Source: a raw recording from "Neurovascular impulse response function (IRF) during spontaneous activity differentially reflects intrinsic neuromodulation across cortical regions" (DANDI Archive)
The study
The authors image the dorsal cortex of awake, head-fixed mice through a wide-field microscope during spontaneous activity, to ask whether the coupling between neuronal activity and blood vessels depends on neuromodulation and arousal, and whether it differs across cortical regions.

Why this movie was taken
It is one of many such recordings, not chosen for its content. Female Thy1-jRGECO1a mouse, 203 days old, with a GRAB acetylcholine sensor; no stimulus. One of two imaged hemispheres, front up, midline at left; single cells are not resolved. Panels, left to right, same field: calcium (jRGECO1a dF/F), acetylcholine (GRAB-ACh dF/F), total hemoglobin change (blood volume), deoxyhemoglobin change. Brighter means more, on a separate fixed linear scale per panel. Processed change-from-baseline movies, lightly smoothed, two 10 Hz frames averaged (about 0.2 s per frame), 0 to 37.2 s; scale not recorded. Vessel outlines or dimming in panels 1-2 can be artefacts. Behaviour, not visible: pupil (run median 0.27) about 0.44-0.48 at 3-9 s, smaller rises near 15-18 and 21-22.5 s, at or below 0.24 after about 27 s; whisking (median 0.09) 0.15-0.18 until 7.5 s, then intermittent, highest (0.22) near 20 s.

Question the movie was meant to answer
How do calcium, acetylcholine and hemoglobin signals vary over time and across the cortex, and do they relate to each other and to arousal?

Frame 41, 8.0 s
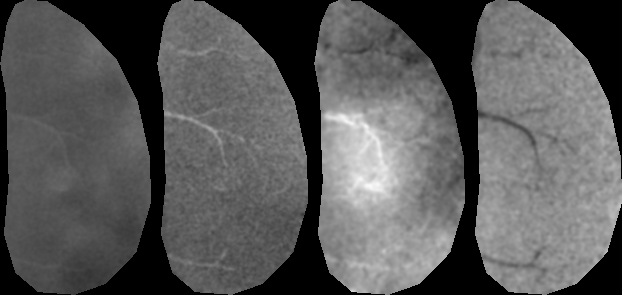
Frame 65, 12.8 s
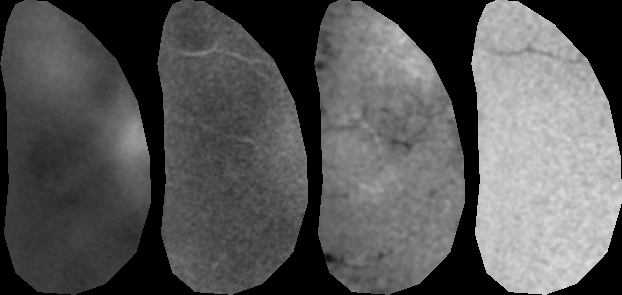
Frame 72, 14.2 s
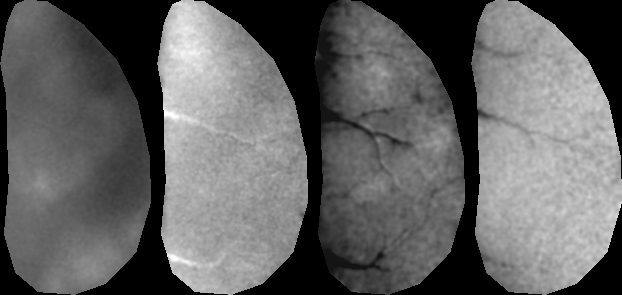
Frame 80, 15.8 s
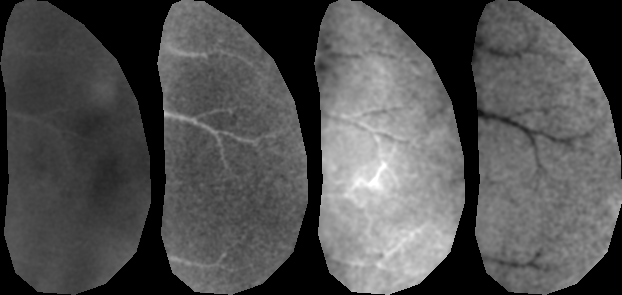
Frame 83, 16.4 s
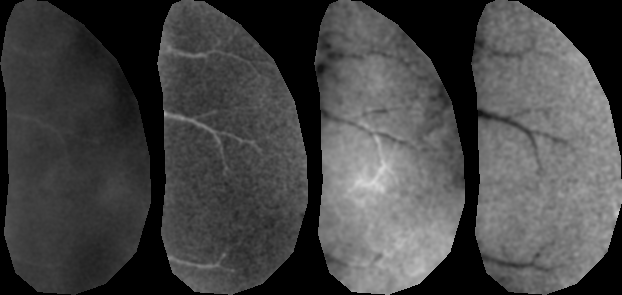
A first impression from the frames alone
Two tributaries of one vein change oxygenation out of step, with the lateral branch usually leading the curved one. Seen: the washout reaches the straight lateral branch first or more strongly (14.8, 21.2, 35.2 s) and then both branches (15.8 s). The curved branch alone stays low at the end (8.4, 16.6-17.0 s). The rebound runs in the same order: the straight branch exceeds tissue first (9.4-10.6, 19.0 s, most of 26.4 s), while the curved branch stands out later (27.6, 32.8, 37.2 s). The notes treat this vein as a single readout. Inference: the branches drain territories with different transit times or different oxygen balance, the curved one serving the medial focus. A global change in flow alone would not easily give a repeated order. Exceptions exist: both branches are high together at 34.0 s.

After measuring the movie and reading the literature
Vein branches report oxygen changes of different regions
In one recording of a mouse's brain surface, two branches that join to form one vein change their oxygen level a few tenths of a second apart, and the difference follows blood volume in the cortex around each branch, so that vein is not one uniform readout.

Two tests could not be run: no flow or angiography image confirms which vessels are veins or where they drain, and this hemisphere has no second recording. A spatial test run afterwards weakened the generality: in other movies only 6 of 12 branch pairs pass it.

The vein here forms from a straight lateral branch and a curved branch beside the medial active zone. The first reader saw them change oxygenation at different times, and the pixels agree. With adjacent tissue subtracted, the curved branch lags by 0.3 s (bootstrap 0.1-0.9 s); the straight branch is first in 8 of 9 events, three by 0.1 s or less. Halves of one branch agree within 0.1 s, neighbouring tissue has no lag, and artificial lags are recovered correctly. The order reverses at 30-33 s and at the 25-26 s rebound, and the branches are equal at 27.6 and 37.2 s.

A delay is not the best description. It explains 56% of the curved branch, whereas medial blood volume explains 84%. The branch difference follows the blood-volume difference around the two branch tips (r -0.82) in 3 of 3 stretches of the clip, better than random places at the same distance. After the long arousal episode the lateral cortex loses its extra blood first while the medial focus stays engorged, which is when the curved branch alone stays low. The straight branch is less specific: in one stretch it follows medial and lateral equally. I infer that each branch reports its own region's supply and use; cause, drainage and transit time remain untested.

Elsewhere, siblings were out of step in 3 of 4 other movies measured, one pair in mouse Thy1_110 repeating its 0.3 s order in both recordings. The opposite hemisphere of this mouse gave no clear lag and 0 of 3 pairs passing the spatial test.

The shared trunk is not uniform: its northern side follows the straight branch and its southern side the curved one (r 0.59), unlike two control veins. Partly unmixed streams fit, but the offset is 1-2 px.

Processing is unlikely to create the lag: averaging two frames and 1.5 px smoothing treat both branches alike. Smoothing does limit the stream claim. The excerpt was drawn from the half of the run with most pupil variation, so large arousal swings may be over-represented.

The source paper could not be found. The nearest paper opened, PMC11931294, compares separate veins. That venous oxygen reflects the tissue drained is established physiology; what is left as new is the case within one vein.

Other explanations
1) Fixed transit-time difference between equal territories, about 10% as main cause. For: 0.3 s order. Against: a delay explains 56% of the curved branch, and order and sign change at 30-33 s. A contribution is not excluded and needs flow speed, not recorded.

2) Broad anterior-lateral versus posterior-medial brain-state pattern that both branches sample without strict drainage territories, about 8%. For: 6 of 12 other pairs fail the spatial test, and distant veins share the split. Against: 0 of 200 random disc pairs match in this movie.

3) Motion or focus shift, about 3%. Against: branch signals are single-signed across the vessel, and the lag survives removal of abrupt frames.

4) Global flow change with different branch gains, about 2%. Against: gains 1.32 and 1.28; gain alone gives no lag or opposite sign.

5) Crosstalk from a dilating artery crossing near the curved branch, about 2%. Against: the difference follows the vein tree into the trunk. It could bias amplitudes.

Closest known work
Nearest opened: PMC11931294 (passages): awake mouse 2D optical spectroscopy with separate artery, whisker-vein and midline draining-vein traces; draining veins show an early HbT decrease at locomotion. Same: veins of one window behave differently. Differs, and left as new: deoxyhemoglobin timing of two tributaries of one vein, tied to blood volume around each.

PMC7289453 (passages): photoacoustic sO2, dip trough reaching venules about 0.3 s after arterioles. Same: sub-second oxygenation timing along vessels. Differs: arteriole-to-venule order after a stimulus.

PMC8511898 (passages): onset times for large and small pial arteries, veins and parenchyma. Differs: HbT by vessel class, pooled.

PMC12173086 (abstract only, not opened): retinal venules of different regions measured separately for saturation. Same idea of region-specific venous oxygen. Differs: human retina, hypoxia, steady values.

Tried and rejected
- Pure-delay model between branches: 56% of variance.
- Gain-only model: gains nearly equal.
- Calcium as direct driver: relates to the branch difference only at 2.4 s lag (r -0.66, circular p 0.018), r -0.02 at zero lag.
- 'Lateral branch leads' as a rule: not supported.
- Circular-shift p values of a check: too lenient for short clips; replaced by phase and spatial tests, which cut support in other movies from 11 to 6 of 12 pairs.
- A check stopped with an error after its first line; rerun as a check.
- Difference maps of rec_16123992 and rec_16123966 are dominated by shared vein signal; not used.
- rec_16124007 opened, not measured.

